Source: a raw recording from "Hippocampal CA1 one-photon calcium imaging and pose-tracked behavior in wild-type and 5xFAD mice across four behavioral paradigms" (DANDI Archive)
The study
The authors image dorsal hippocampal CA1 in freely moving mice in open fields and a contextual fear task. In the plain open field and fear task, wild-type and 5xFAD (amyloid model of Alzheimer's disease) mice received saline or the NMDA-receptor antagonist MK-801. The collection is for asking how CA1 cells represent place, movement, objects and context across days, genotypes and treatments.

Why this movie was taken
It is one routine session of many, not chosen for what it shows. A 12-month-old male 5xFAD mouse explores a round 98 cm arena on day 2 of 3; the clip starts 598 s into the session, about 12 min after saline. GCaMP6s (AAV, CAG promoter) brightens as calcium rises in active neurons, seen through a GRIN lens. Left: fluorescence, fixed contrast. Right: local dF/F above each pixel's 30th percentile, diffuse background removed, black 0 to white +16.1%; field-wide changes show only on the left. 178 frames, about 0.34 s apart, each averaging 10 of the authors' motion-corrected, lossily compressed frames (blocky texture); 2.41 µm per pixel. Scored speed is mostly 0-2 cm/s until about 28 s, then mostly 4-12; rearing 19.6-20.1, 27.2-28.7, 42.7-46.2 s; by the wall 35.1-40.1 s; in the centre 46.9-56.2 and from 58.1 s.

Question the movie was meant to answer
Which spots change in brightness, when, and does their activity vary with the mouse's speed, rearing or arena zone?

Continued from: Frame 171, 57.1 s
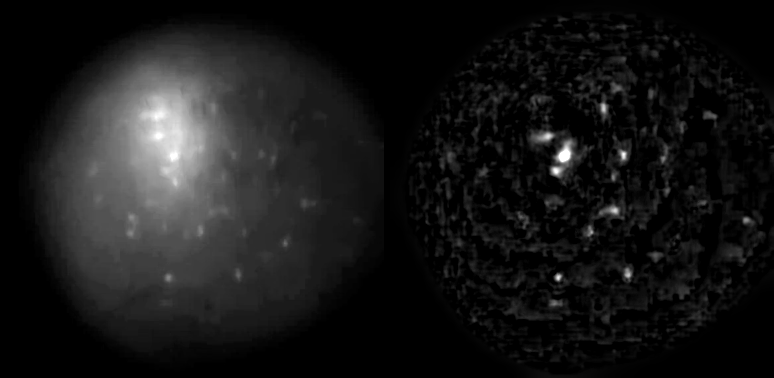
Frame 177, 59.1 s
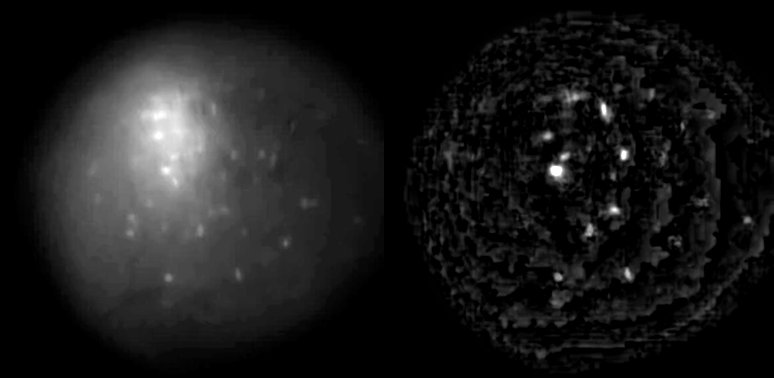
The cell just above the lower tip of the densely fluorescent region appears to fire again, so its dimming at 57.1 s was a lull rather than the end of its activity. It brightens at 57.4 s, saturates dF/F by 57.8 s and stays clipped through 59.1 s, standing out in the raw view too. A fresh burst fits this abrupt recovery; the raw signal has more than doubled by 57.8 s and then eases. Its upper neighbour shrinks over the same two seconds to about a third of its peak, and the source to the side fades with it, as expected when firing slows and calcium clears. These opposite courses support separate cells, not shared background.

Beside the dense region, an elongated source strengthens from about 58.1 s, near the scored return to the centre, while a cell farther down gains modestly from 57.8 s. The restarted burst precedes that return, so centre entry did not trigger it; a place response in the elongated source is possible but unproven. The bright-at-rest lower-margin cell dims after 58.1 s, but strengthening peripheral bands leave a background contribution possible.

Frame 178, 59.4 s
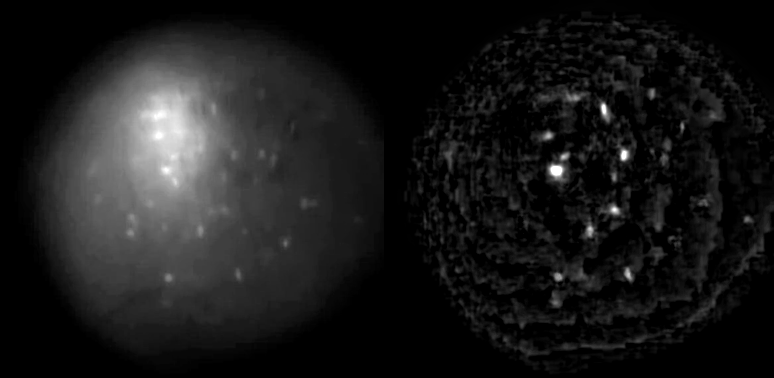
CA1 keeps the same active set over this third of a second, and no cell clearly starts or ends a burst. The cell just above the lower tip of the densely fluorescent region stays clipped, while the elongated source beside that region, the compact cell near it and two cells farther down hold close to their earlier levels. The interval is short compared with GCaMP6s decay, so this steadiness fits either continued spiking or the slow tail of recent spikes. The upper neighbour's remnant also persists, as slow clearance predicts. The background between the outer cells shifts without matching changes in the cells.

Across the minute, small sets of cells took turns, with activity lasting from about a second to over 20 s. Onsets and declines often fell before or after changes in rearing or zone. The field-wide raw glow, by contrast, followed the mouse's movement, low in the early stillness and again as it stopped during the third rear, and higher during walking; its source is not identified. With one pass through most states, tuning of single cells to speed, rearing or place remains untested, and one 5xFAD mouse cannot show a genotype effect.

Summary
CA1 pyramidal cells combine CA3 and entorhinal input under local inhibition. Spiking admits calcium, GCaMP6s brightens, and slow clearance smears each burst. Throughout this minute, small sets of cells took turns, with no burst shared by the resolved cells. While the mouse was mostly still (0-28 s), a field-edge cell held a flat plateau to about 21.5 s, then faded over some 15 s, as brief bursts moved among cells in and below the densely fluorescent region (notably 8.1, 16.8 and 21.5 s). Another cell burst at 26.5-27.9 s and held a lower plateau to about 39 s. Two cells rose together near the wall at 34.9-36.6 s, then declined separately. After a quiet spell at 44-48 s, a cell above the lower tip fired strongly from 50.0 s, again at 53.7 s and 57.8 s, with several cells joining in the centre. The diffuse raw glow of the whole field rose about 20% at 18-20 s, fell as much at 42-44 s as the mouse slowed in the third rear, and recovered with walking. Varied time courses suggest cell-specific drive, though blur, clipping and changing background limit the reading.

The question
The movie answers this partly. Which spots change and when is fairly clear: the field-edge cell (0.0 and 22.2 s, nearly gone at 36.6 s), the upper-margin and low dense-region sources (22.2 s), the pair below that region (36.6 s), and the cell above its lower tip with others beside the region (52.0 and 59.4 s). What varies with speed is the field-wide raw glow, which the dF/F view removes: it correlates with two-second mean speed (r about 0.8), more strongly than when the two records are shifted in time. The same comparison was positive in three of four other sessions checked and absent in one, so it is not universal. The glow could be calcium in out-of-focus cells and processes, blood flow, focus or stray light. Among single cells, the field-edge cell is not a good speed candidate, since it began to fade about 7 s before sustained walking. More cells were active on average after 28 s, but slow drift could give that. No rear or zone change had a consistent response: the glow rose around the first rear and fell during the third, many onsets and declines came before such changes, and the bright-at-rest lower cell spanned several. Tuning cannot be tested with so few repeats and without frame-by-frame position.

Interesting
1. The diffuse glow follows movement while resolved cells do not follow it together. In striatum such haze reflects summed activity of many axons and dendrites (PMC6338468). Resting spots keep much of their contrast as the glow changes, which argues against simple defocus, but blood flow is untested. Record a calcium-insensitive channel at the same time.

2. The field-edge cell kept a nearly constant signal for about 21 s and then faded far more slowly than single bursts here, whose half-decays are about 1.3-2 s. It could be a tonically firing interneuron, a persistently active pyramidal cell, or a cell with poor calcium clearance. Long plateaus also occur in a wild-type clip, so the 5xFAD genotype is not needed. Identify the cell's type and its distance from plaques by histology.

3. One site above the lower tip is active at 8.1 and 21.5 s, near-still, and more strongly and for longer from 50.0 s, walking in the centre. Its centre matches to within about a pixel, so one cell driven differently by state or place is likely, though overlap is possible. Extract sources with a demixing method and compare event sizes by speed and place.

4. Several spots stay bright in the raw view with little dF/F. They could be overfilled cells or have raised resting calcium. I am unsure, since the percentile baseline also hides constant activity. Compare wild-type littermates with a ratiometric or lifetime calcium sensor and plaque staining.

